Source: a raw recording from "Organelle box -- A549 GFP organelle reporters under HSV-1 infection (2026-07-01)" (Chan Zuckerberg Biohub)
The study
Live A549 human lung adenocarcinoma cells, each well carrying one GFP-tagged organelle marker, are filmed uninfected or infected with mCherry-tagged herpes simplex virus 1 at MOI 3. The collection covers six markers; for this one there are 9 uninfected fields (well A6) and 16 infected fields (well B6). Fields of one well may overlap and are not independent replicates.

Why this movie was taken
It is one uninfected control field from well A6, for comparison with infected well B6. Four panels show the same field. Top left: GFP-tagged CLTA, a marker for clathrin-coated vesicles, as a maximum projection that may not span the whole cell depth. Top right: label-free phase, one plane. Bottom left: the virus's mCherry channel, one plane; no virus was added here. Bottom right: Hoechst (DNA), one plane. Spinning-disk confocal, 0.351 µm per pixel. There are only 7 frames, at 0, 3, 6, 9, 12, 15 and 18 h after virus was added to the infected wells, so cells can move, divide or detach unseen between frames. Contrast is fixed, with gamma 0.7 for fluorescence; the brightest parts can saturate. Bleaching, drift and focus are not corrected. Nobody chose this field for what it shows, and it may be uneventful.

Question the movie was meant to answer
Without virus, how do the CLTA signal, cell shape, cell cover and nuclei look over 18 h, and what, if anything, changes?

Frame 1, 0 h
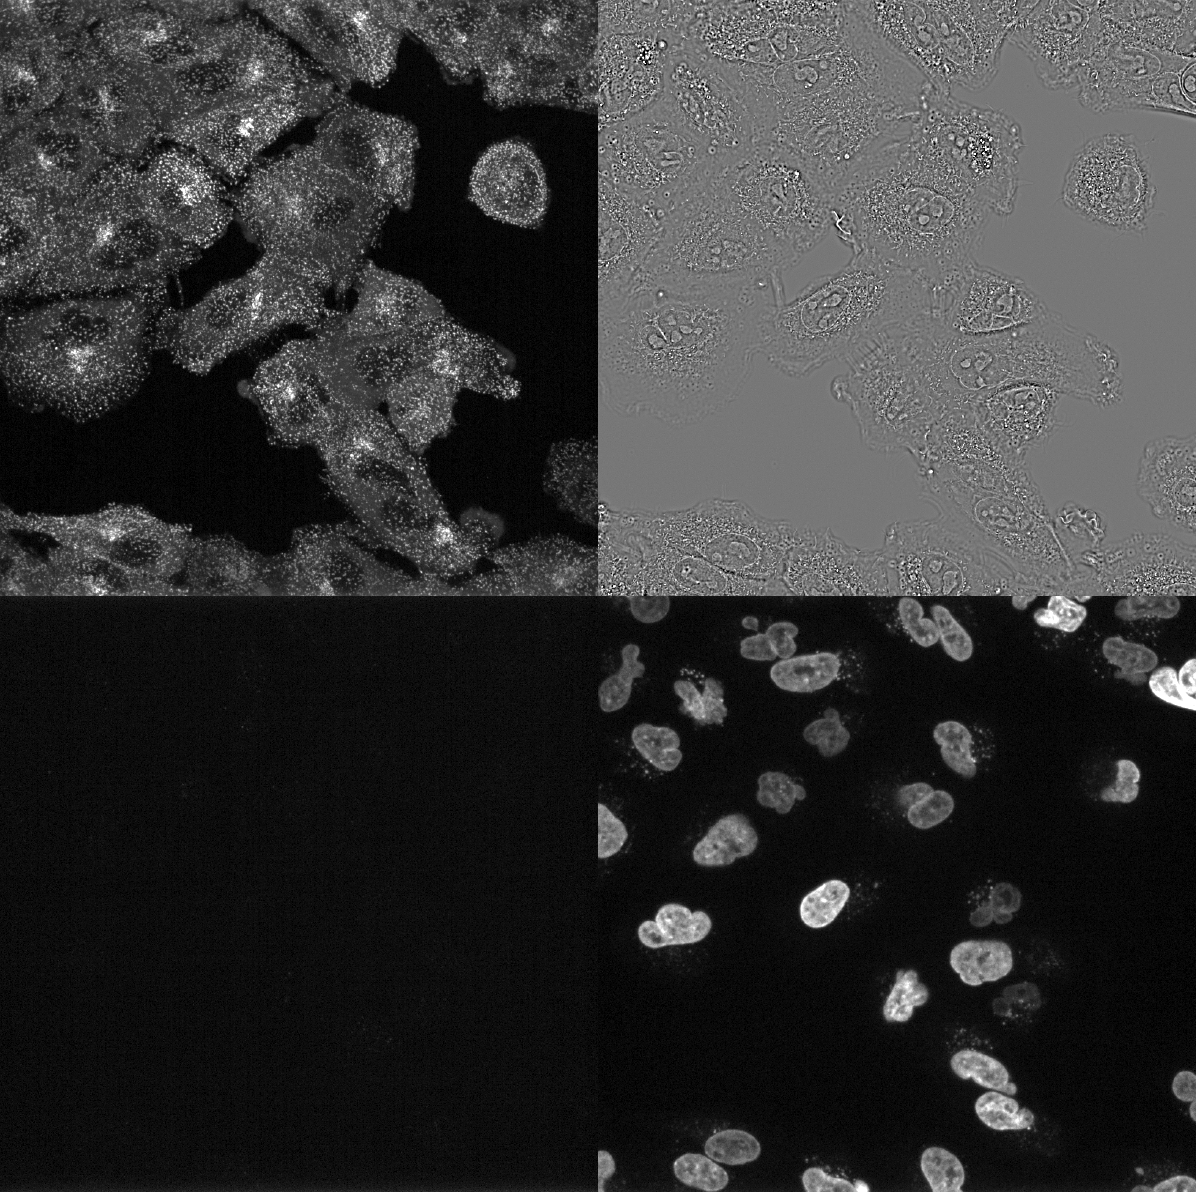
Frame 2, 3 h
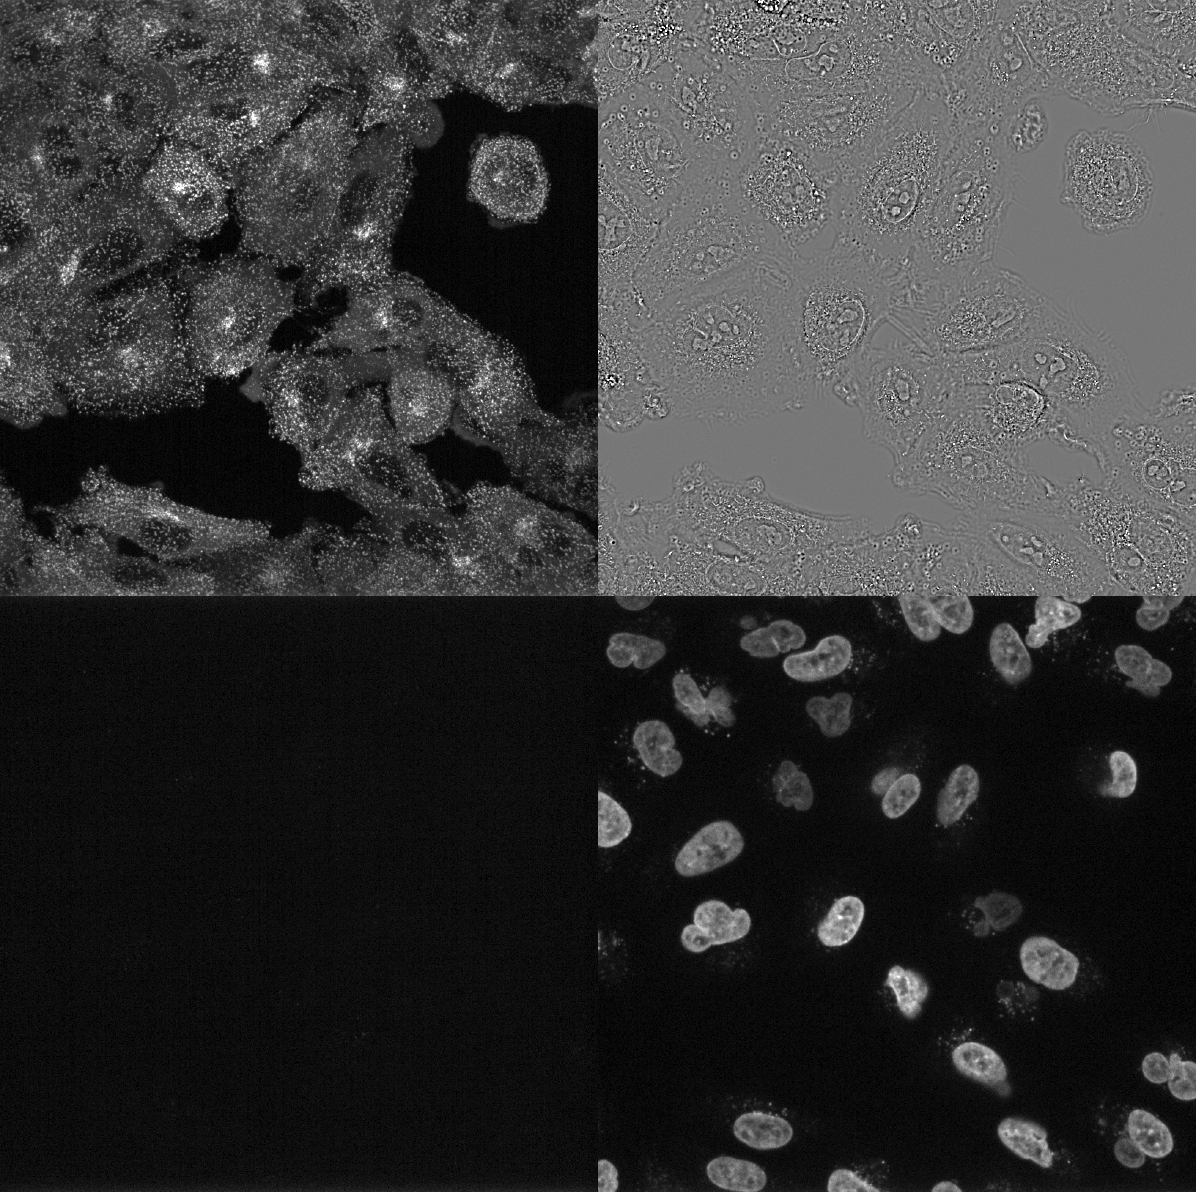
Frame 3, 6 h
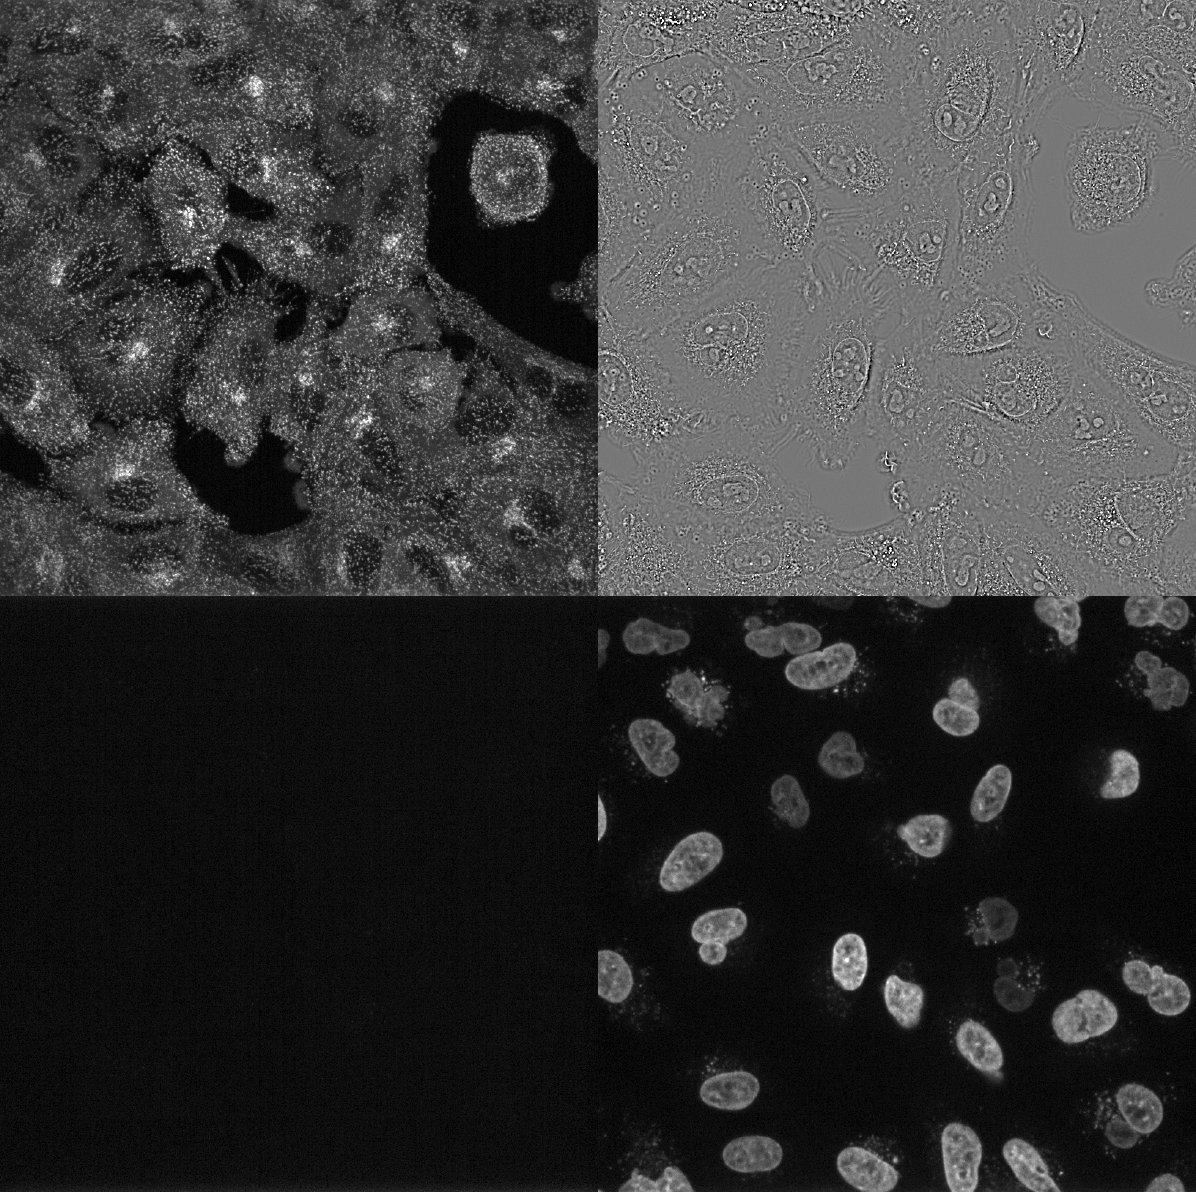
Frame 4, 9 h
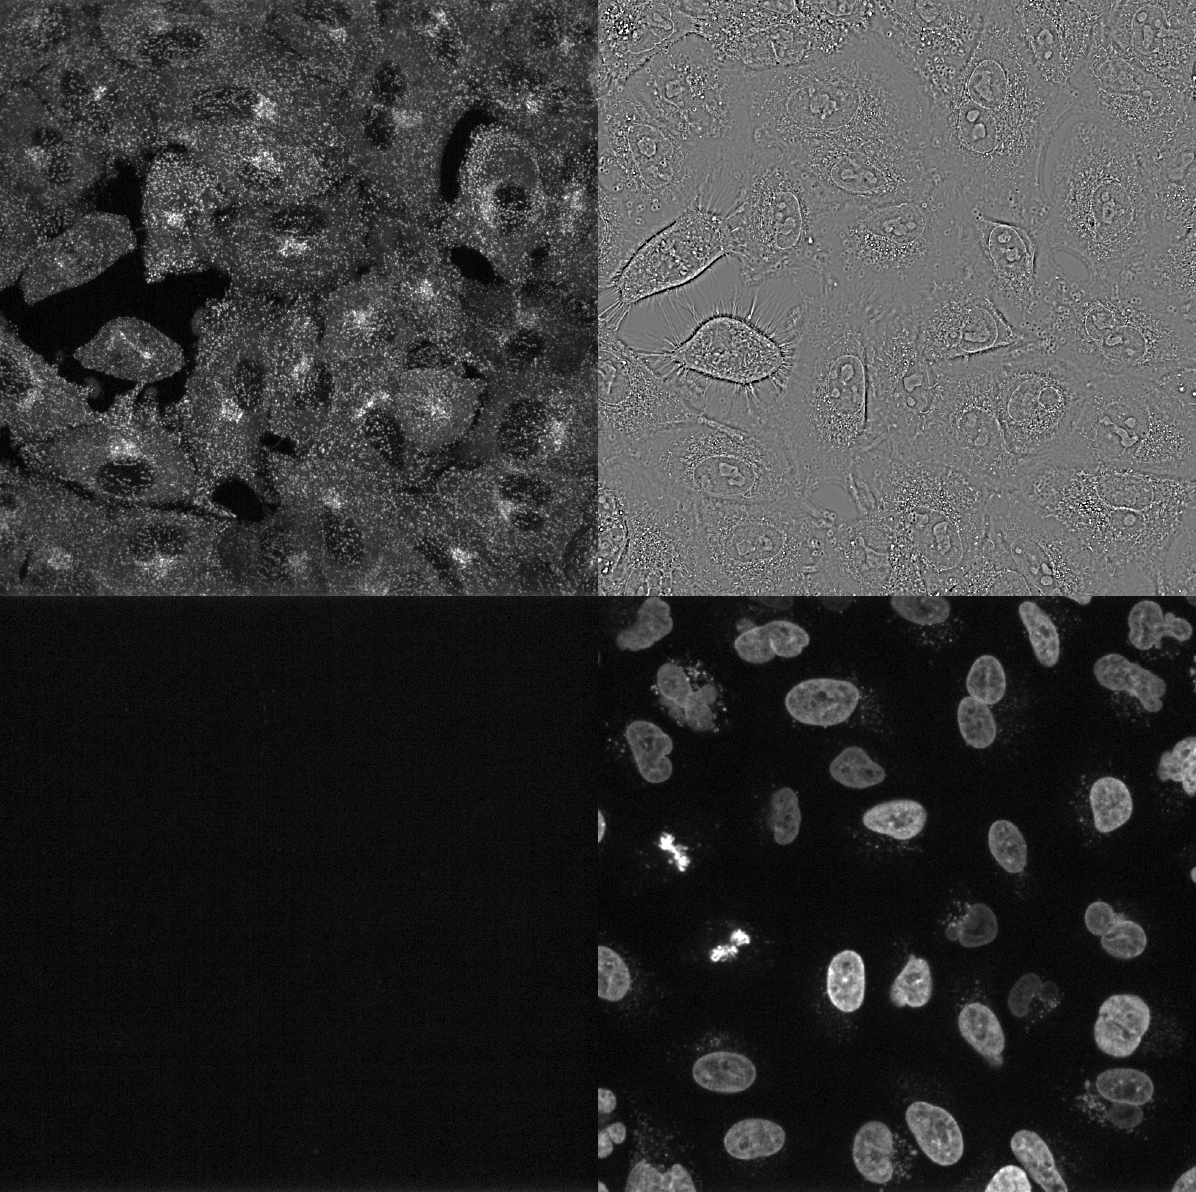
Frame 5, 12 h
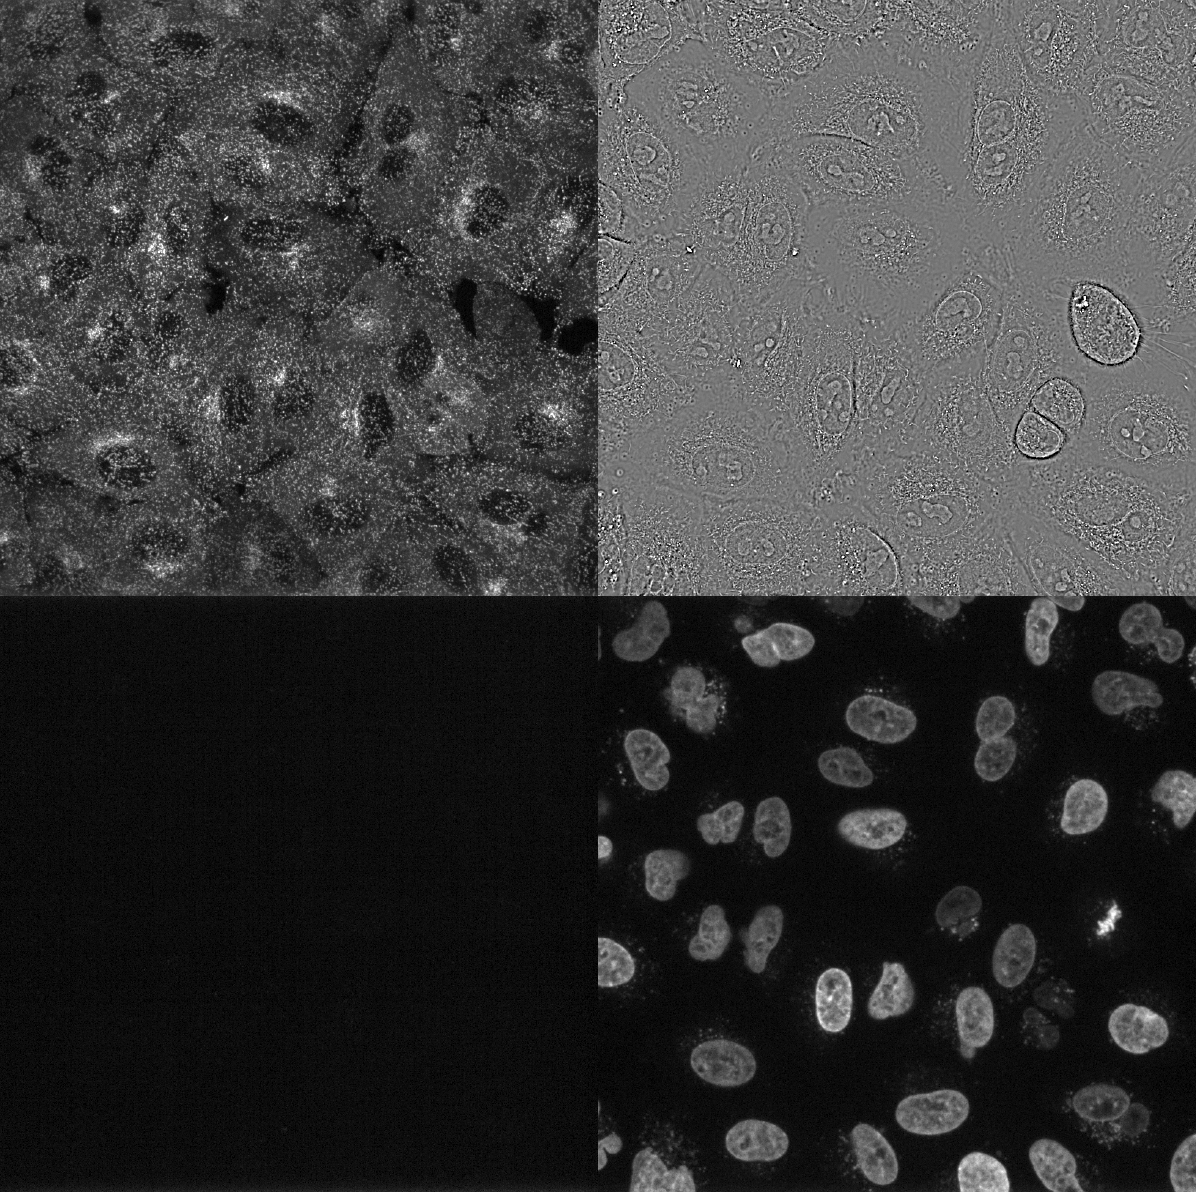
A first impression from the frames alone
Hoechst-dim state is clustered and apparently inherited through division. Seen: two neighbouring nuclei are much dimmer than adjacent, equally focused nuclei from 0 h. The lower cell is replaced by two compact dim-nucleus cells by 12 h and the upper by a similar pair by 15 h, and these stay dim to 18 h. Inference: the two founders may be sisters, because they are adjacent, equally dim and divide within a few hours of each other, so dimness would be a clonal state rather than a focus or loading accident. Established: ABCG2-type efflux makes dye-low side populations in A549. Lineage is inferred at 3 h sampling.

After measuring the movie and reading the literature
Faint-DNA-dye cells have faint-dye daughters
Two uninfected lung cancer cells with very faint DNA-dye staining each appear to divide into two equally faint daughters, but sharing out a limited amount of dye may be enough to explain it, and no inherited cell state has been shown.

The causal tests are missing: no efflux inhibitor, Z-stack, second DNA label or staining protocol is available. Why these cells hold little dye is therefore untested.

What is seen: in this uninfected field two of two Hoechst-dim founders are each replaced by two dim nuclei. The upper founder reads 0.048-0.055 for 12 h and the lower 0.046-0.086, against 0.15-0.59 for nearby bright nuclei. Focus is not the main reason: dim nuclei keep rims and fairly sharp edges, 1.57 px against 1.07-1.20 for brighter nuclei and 3.74 after blurring. At 12 h and 15 h, touching rounded cells in phase coincide with the dim pairs. Neither division was filmed, so lineage is strong inference.

Clustering is not established. The founders are 28-36 µm apart, closer than 95-97% of pairs by a post hoc test, with a bright nucleus between them at 0 h. Moran's I is not significant at any of five times. Whether they are sisters cannot be tested.

Does the resemblance need an inherited state? Probably not. In four of four uninfected fields of one well, total Hoechst at 18 h is 0.93-1.08 of its start while nuclei rise 1.4-1.7 fold, with or without segmentation. Undivided nuclei do not gain stain: 259 linked steps have a median of -0.053 log2. Sisters resemble each other more than random pairs, also in the five divisions without a dim founder (0.21 vs 0.72 log2, p=0.042). A limited dye supply shared at division would do this.

Several measurements resist that account. Density halves in only three of seven divisions; in four, including both dim families, it stays at 0.92-1.50 of the mother's. The upper family's summed signal reaches 1.50 at 18 h. Mother-daughter correlation is 0.79 over seven families but not significant over the five others (0.70, p=0.19). Undivided nuclei lose a little signal, so flat totals also need some gain, such as arriving cells. Single slices and rounded daughters make all these ratios rough. I put passive sharing at about 60% and an inherited low set point at about 15%.

The nearest paper opened, PMC5113006, reports ABCG2-linked, continuous Hoechst differences in A549, and clones that regenerate both dim and bright cells. Brightness is continuous here too. What is left as new is two inferred dim families over one generation. The record has no paper and does not mention dim nuclei.

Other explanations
Heritable efflux-high (ABCG2/side-population) state, about 15% as something inherited beyond shared dye. For: A549 has a side population (PMC5113006); the dim level did not fall after division in the upper family. Against: brightness is one continuous distribution (116 nuclei at 3 h, BIC 233 for one Gaussian in log units, 248 for two). Untested: inhibitor, second label. Efflux as the reason the founders were dim at 0 h, without inheritance: plausible, about 30%, untested.

Focus. Against it: rim and edge measures. A single slice can still alter absolute levels, particularly of rounded daughters. About 5% as main cause.

Low DNA. A 3-5 fold deficit exceeds the G1/G2 factor of 2 (inference); untested without a second label. Under 3%.

Bleaching or leak. The slow loss in undivided nuclei fits either; too small to create a 3-5 fold gap already present at 0 h.

Dye held in cytoplasmic puncta. Puncta surround both founders and many brighter nuclei; ratio not measured.

Founders as sisters. Untestable; both are dim at the first frame.

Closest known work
Nearest, PMC5113006 (opened). Same: A549, Hoechst 33342, continuous staining differences tied to ABCG2. Differs: flow cytometry and modelling, no filmed lineages. Its clones from single ABCG2-high or -low cells all held both SP and NSP cells after 30 days, against a stable clonal state but not against memory over one division. What is left as new: two inferred one-generation dim families on film.

PMC2234429 (opened): A549 side population sorted by Hoechst; expression arrays, no lineage.

PMC6000669 (not opened; abstract): A549 SP 5.93%, 0.32% with verapamil.

PMC6123973 (not opened; abstract): Hoechst kept in the medium for live DNA measurement.

PMC3759284 and PMC6446909 (not opened; abstracts): dye halving at division with other dyes.

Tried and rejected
Focus: rejected as main cause for the founders, with blurred control; the first edge measure failed and gave no values. Field-wide clustering: not shown in this movie. Two populations: not favoured. Strict dye conservation: narrowed, because undivided nuclei lose signal slowly and only 3 of 7 divisions halve density. Mother-daughter correlation: not significant without the dim families.

Could the data handling produce it? Hoechst is one slice, not a projection, so integrated dye per nucleus is only approximate. Gamma was undone; the black point does not clip the background, which stays above zero. Image reduction cannot create a several-fold gap. Three-hour sampling could hide a mistaken lineage. Dim and lobed nuclei segment poorly, so families were measured at hand-placed centres; two lower-family values at 15-18 h overlap a neighbour or puncta and were left out of the ratios. Divisions were chosen by eye, not at random.

